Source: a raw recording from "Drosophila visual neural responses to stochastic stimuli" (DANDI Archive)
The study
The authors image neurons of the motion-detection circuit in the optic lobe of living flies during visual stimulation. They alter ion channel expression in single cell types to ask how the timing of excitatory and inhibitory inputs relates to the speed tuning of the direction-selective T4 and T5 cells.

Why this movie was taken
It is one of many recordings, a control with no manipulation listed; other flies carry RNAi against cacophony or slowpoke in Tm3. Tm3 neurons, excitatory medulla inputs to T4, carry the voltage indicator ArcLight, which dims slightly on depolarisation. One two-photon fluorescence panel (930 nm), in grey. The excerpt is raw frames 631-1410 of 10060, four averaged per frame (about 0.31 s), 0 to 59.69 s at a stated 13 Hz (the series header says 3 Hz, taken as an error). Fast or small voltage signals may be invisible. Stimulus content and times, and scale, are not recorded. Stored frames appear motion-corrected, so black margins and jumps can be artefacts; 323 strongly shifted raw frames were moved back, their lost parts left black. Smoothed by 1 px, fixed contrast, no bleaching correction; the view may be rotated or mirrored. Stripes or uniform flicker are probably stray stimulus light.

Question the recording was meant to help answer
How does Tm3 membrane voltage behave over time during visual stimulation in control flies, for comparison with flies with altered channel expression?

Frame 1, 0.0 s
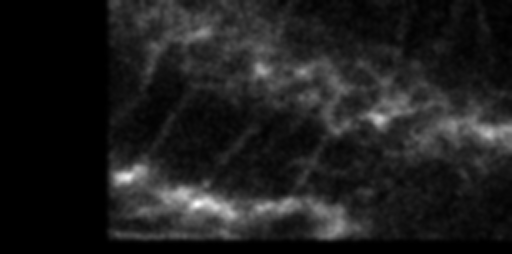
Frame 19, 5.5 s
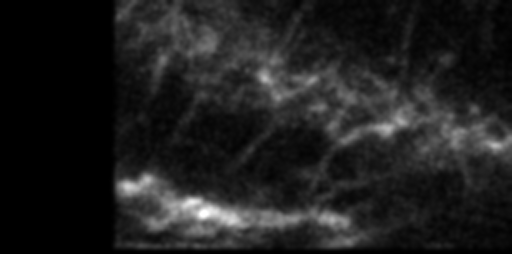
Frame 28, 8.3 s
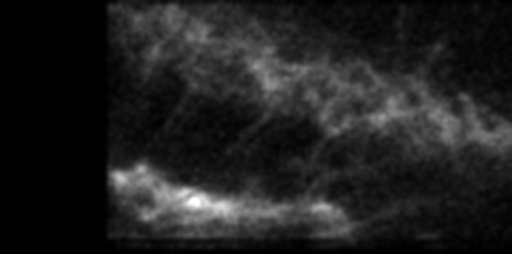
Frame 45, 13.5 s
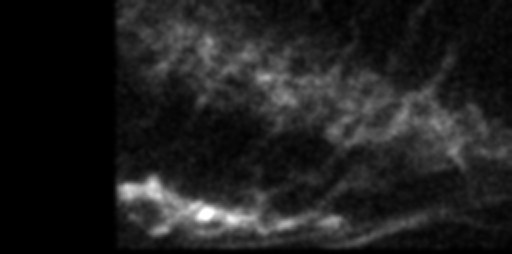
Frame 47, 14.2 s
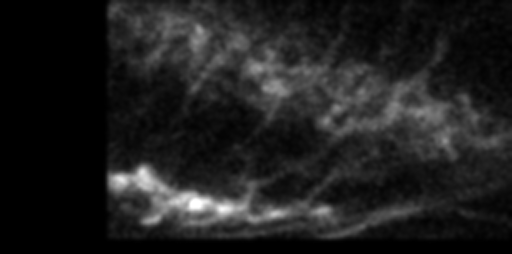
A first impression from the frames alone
Two sets of connecting neurites are sectioned in the same order, from the deep arbor toward the outer arbor, so the slow drift acts as an accidental depth scan. Frames: at 0.0-3.4 s several neurites cross much of the gap; by 8.3-13.5 s their visible parts survive mainly near the upper arbor, then vanish. Later another neurite starts as a stub on the lower clump (about 20.6-24.3 s), lengthens through 25.5-37.2 s, can be followed across the gap at 40.9-46.2 s, then loses its lower end and remains only near the upper arbor at 51.1-58.2 s. Growth and retraction within seconds are implausible. Inference: depth drifts mostly in one direction, and neighbouring Tm3 axons share a tilt relative to the optical plane. The notes call the changes drift but do not point out this repeated order. It could allow axon paths to be rebuilt, and it means a fixed region of interest samples different membrane over the minute.

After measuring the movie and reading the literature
Slow focus drift sweeps through tilted nerve fibres
In one fly, over one minute, six of seven thin nerve fibres that were followed lost or showed their visible part in the same order from lower to upper end, most likely because the focus drifted slowly through tilted fibres, so a fixed spot in the image did not stay on the same piece of cell.

What could not be tested comes first. No z-stack, scale or objective log exists here, and only 780 of 10060 raw frames, averaged in fours, were available. Depth is therefore inferred, and the steadiness of drift over the whole recording is unknown.

Tm3 neurons join layers of the medulla by thin, roughly parallel neurites, visible here in a dark gap between a broad upper arbor and a bright lower layer. After registration, 6 of 7 tracked neurites follow one order, from lower end to upper end; the seventh, F, overlaps another and shows none. Three (D, E, G) both appear and fade in that order within the minute. Three (A, B, C) are present at the start, so only their fading is seen. D begins as a stub near frame 71, spans the gap around frames 120-140, and remains only near the upper arbor after frame 171. E and G form a middle set that the first reader did not list.

An automatic test agrees: 60 of 70 pairs have the lower point leading. But these are only seven clusters; six agree and one is opposite, and the bias weakens to 88 against 44 when faint ridges are admitted. Averaging and filtering are too brief to create the order; selecting this minute may have picked an unusual episode.

Drift through tilted neurites is the best explanation, at about 90%. The segments stay in place while the visible window slides along them, and both layers change with them. Image similarity falls from 0.95 to 0.45 over 100 frames and then levels off, with no return to an earlier view. Wider shifts (0.49-0.56 at best for distant frames) and in-plane rotation do not restore it. Out-of-plane rotation may contribute. Growth, bleaching and voltage do not fit.

None of five other flies shows comparable drift, though two decline slightly. The order test was run in one, rec_15983101: it found no sweep, yet recovered artificial ones added to it.

In this fly, bright registered 16-pixel tiles vary slowly by a median 71% of their mean over the minute, against 11-23% in five others. In frames 101-150 alone the figure is 18%, so the problem comes from the longer drift. Lateral registration does not remove it. How the authors treated this recording is unknown, as the paper could not be opened.

The nearest opened paper, PMC7318612, already shows axial motion altering fixed-region signals and corrects it with a reference volume. What remains is one instance in one fly: an imaging artefact, useful for quality control, not new biology.

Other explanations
1) Out-of-plane rotation or shear mixed with axial drift: about 25% as a contributor; it would also move the section along a neurite. In-plane rotation alone is not supported. Untestable without a stack.

2) In-plane drift, motion correction or cropping: about 3%. Jumps and crops exist, but the order survives registration and NCC stays low after shift search.

3) Growth and retraction of neurites: below 1%. It would need the same order in six neurites in seconds while both layers change; established knowledge makes it implausible.

4) Bleaching or voltage: below 1%. D, E and G appear as well as fade; global brightness changes 0.5%.

5) Deliberate refocusing: about 3%; change is gradual but no objective log exists.

6) Averaging or smoothing: below 1%. Four-frame averaging (0.31 s) and the 1.5-3 frame temporal filter are short against visible windows of about 35-70 frames, and cannot create an order. Excerpting could: this minute may be an unusual drift episode within 10060 frames.

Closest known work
PMC7318612 (passages read), the nearest: two-photon z-motion makes ROI signals in a 60 s trace rise or fall depending on depth, with depth estimated per frame against a reference volume. Same: axial motion makes a fixed ROI sample different structure. Different: mouse cortex, movement-linked excursions, reference stack. Left as new: only this one instance, a one-way drift ordering tilted fly neurites.

PMC6797552 (passages read): EM of Tm axons crossing the medulla into chiasm bundles; no imaging drift.

Listed only, not opened: PMC7187339 (review of motion artefacts); PMC12214772 (two-photon in moving animals); PMC5435463 (T4-input connectome).

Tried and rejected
Neurite F: no order (rho 0.26), overlaps C.
Threshold 1.0 in the automatic test: 88 vs 44, with many noise pairs, so weak.
One opposite cluster of 4 pairs: kept as a count against.
Spectral ordering of frames: folds the last third, rho 0.92.
Spectral ordering as a drift test in other movies: rejected; it gave rho 0.78 (rec_15983101) and -0.95 (rec_15983428) although NCC is nearly flat, so it detects slight trends too. I therefore say 'no comparable drift', not 'no drift'.
Neurites above the upper arbor: 29/12/8, median lag 2 frames, weak; not claimed.
Fixed-tile variation in frames 101-150 alone is only 18%, within the other movies' range, so the large variation needs the whole minute.
Micrometres, tilt and naming of the layers: not decidable.

